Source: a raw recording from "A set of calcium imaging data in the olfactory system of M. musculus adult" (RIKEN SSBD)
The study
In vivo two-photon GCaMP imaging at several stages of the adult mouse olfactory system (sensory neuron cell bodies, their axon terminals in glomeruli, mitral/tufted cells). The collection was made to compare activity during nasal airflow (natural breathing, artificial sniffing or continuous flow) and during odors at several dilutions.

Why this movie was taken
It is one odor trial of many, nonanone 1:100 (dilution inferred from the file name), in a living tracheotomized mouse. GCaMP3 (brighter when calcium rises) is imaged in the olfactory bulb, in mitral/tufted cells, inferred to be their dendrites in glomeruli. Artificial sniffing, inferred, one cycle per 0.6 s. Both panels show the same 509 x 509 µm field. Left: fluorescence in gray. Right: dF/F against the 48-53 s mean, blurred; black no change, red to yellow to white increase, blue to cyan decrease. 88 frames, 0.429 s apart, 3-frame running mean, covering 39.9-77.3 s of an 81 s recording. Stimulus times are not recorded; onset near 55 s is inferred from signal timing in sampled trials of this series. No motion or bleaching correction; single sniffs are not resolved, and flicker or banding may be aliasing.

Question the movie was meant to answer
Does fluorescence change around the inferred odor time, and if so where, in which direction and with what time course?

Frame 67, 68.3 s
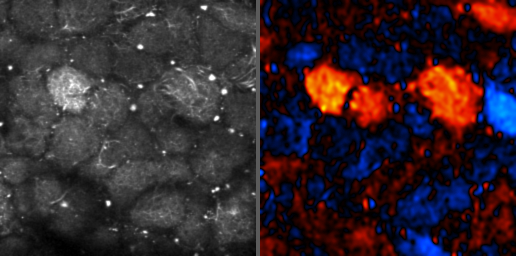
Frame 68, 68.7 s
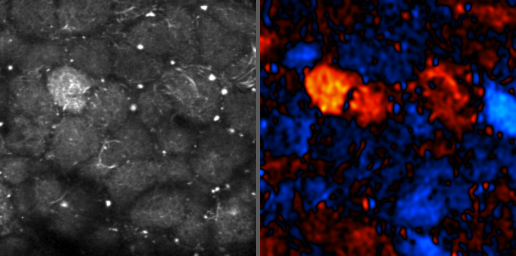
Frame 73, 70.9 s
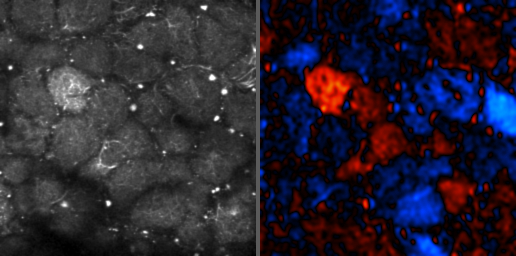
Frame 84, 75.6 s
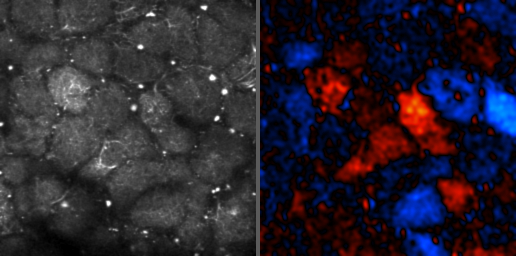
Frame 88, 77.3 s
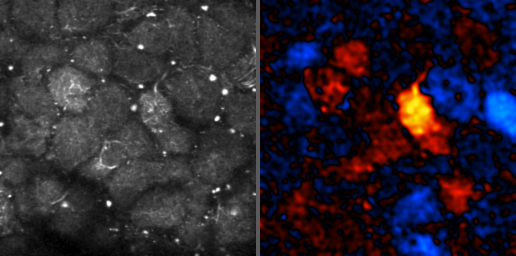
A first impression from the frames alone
A strong, fast-adapting odor channel switches on again 5-6 s after probable odor offset and is still rising when the movie ends. Seen: the tuft is slightly negative from 68 to 73 s, gains a few inner hot spots at 73.9 s, fills by 75.6 s and is strongest at 77.3 s. A thin process above it brightens in both panels, while the adjoining fibre-rich tuft stays negative. The earlier notes report the same reactivation in two repeats, 1-2 s earlier. The background does not predict a delayed, channel-specific, growing off-response. Inference: it could be rebound or disinhibition amplified by coupling within the tuft, cortical feedback, or recovery of airflow drive in receptors that had adapted. The start from inner patches suggests that a few dendrites lead.

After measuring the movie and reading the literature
Smell-bulb unit lights up again after odor
In all three recordings of one mouse smell-brain field, one small tuft of nerve branches that fired strongly and then fell nearly silent during a long odor became active again about 4-6 seconds after the odor probably ended, for a reason these movies cannot show.

The decisive tests are missing: no blank, airflow-off or varied-duration trial, stimulus log or sensory-terminal movie. So the event is established and its cause is not.

Mitral and tufted cells send dendritic tufts into glomeruli, each fed by one receptor type. Nonanone drives many glomeruli here from about 55 s until their signals fall together near 67 s, taken as odor offset. One small tuft beside a fibre-rich glomerulus peaks at +257%, decays to +18% by 64-66 s while its neighbour holds +180%, dips to -10%, then leaves its floor at 73.0 s and reaches +89% in the last frame. A process at its top brightens with it (r 0.80) and not with the neighbour (0.36).

It happens in 3 of 3 movies: latencies 5.6, 4.7 and 3.9 s from the response fall, late means +62, +77 and +91%. These are repeats of one field. The repeats level off near 76 s; only the main movie is still rising when the excerpt stops. Shifts stay below one pixel and bright puncta within 4%. A 3-frame mean shifts timing by about 0.4 s but cannot produce a rise lasting 8 to 12 frames.

Who else does it? Of 25 regions segmented without the late period, 1, the region containing the tuft, rises above 15% in all movies; the upper-left glomerulus rises 11-13%. An earlier tile count made this look like a rule for fast-adapting glomeruli. By region it does not hold: 1 of 10 fast adapters against 0 of 15 others (p 0.40), reversed at stricter cut-offs where the merged tuft region changes side, and correlation 0.18. I withdraw that claim. Early patches follow resting brightness, so leading dendrites are not shown either.

Mechanism is inference. Thinning leftover odor with receptor recovery (40%) and release from inhibition or feedback (38%) are close. The first explains the overshoot and the lingering signal elsewhere, but the right-edge adapter never returns and the tuft is not clearly first at odor arrival. The second fits the undershoot (weak correlation -0.37, p 0.07, partly built in), but more deeply suppressed regions do not rebound and the delay is long. An unlogged valve or airflow event (13%) remains possible.

The source paper was unreadable and its figure S4 may show this; the record does not. The nearest paper, PMC13066794, reports long OFF activity in mitral/tufted glomeruli, in ensembles anticorrelated with ON responses. What is left as new is a strong ON channel that goes quiet and returns after a gap: a new case of a known kind, in one tuft.

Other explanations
1. Release from bulbar inhibition, rebound or cortical feedback (about 38%). For: a small undershoot precedes the rise; across 25 regions a lower post-odor level goes weakly with a larger rise (Spearman -0.37, p 0.07; partly built in, since the rise is measured from that level); circuit OFF responses are published. Against: 4-6 s and slow growth are long for intrinsic rebound; more deeply suppressed regions (low pair, right edge) do not rebound.
2. Unlogged second stimulus, valve or airflow change (about 13%). For: onsets at 71.7, 71.7 and 73.0 s. Against: the main movie lags by 1.3 s and most strong responders do not move. Not excluded.
3. Recovery of airflow drive alone (about 5%). Against: overshoot of the airflow baseline.
4. Spontaneous event (about 2%). Against: 3 of 3 movies, baseline SD 0.02-0.03.
5. Motion, focus, bleaching, averaging or display (about 2%). Against: stable puncta and registration, both panels agree, 8-12 frames long.

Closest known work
Nearest: PMC13066794 (opened): mitral/tufted dendrites in mouse glomeruli, 5 s odors checked with an odor sensor, long-lasting OFF responses. Same: compartment, two-photon GCaMP, activity after offset. Differs: OFF ensembles are distinct from and anticorrelated with ON ensembles at population level; here one strong ON responder adapted and came back. That is a single-glomerulus exception, not a contradiction of a population result. The passages read do not describe a 4-6 s gap; its figures were not seen.
PMC3578271 (opened): offset-locked calcium responses in juxtaglomerular neurons; other cells. PMC6397952 (opened): some mitral/tufted cells respond to concentration decrements; sniff time scale, spikes. PMC11908152 (opened): non-monotonic concentration responses of mitral/tufted glomeruli, attributed to inhibition and not rapid adaptation; no post-odor return in the passages read. PMC8474650 and PMC4585128, both opened: adaptation and recovery, no spontaneous return in the passages read. PMC5719977, PMC8059884, PMC3610170, PMC9352350, all opened: no match in the passages read; PMC3610170 attributes apparent offset responses to sniff bursts. PMC6666444 not readable.
Left as new: the sequence in one channel of strong onset, near-silence during odor, gap, delayed return.

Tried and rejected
General link between fast adaptation and late return: suggested by tiles, not supported by regions; withdrawn. Motion, focus, gain, bleaching, repeated frames: rejected. Running mean or blur as cause: rejected. Spill from the fibre-rich neighbour: rejected, it stays below baseline. Spontaneous activity: rejected by 3 of 3. Strict single-channel specificity: not exact. Leading dendrites: not shown. Earliest onset as a sign of highest sensitivity: inconclusive. Trend of size and delay with file number: monotone in three files whose order is unknown, so not evidence.

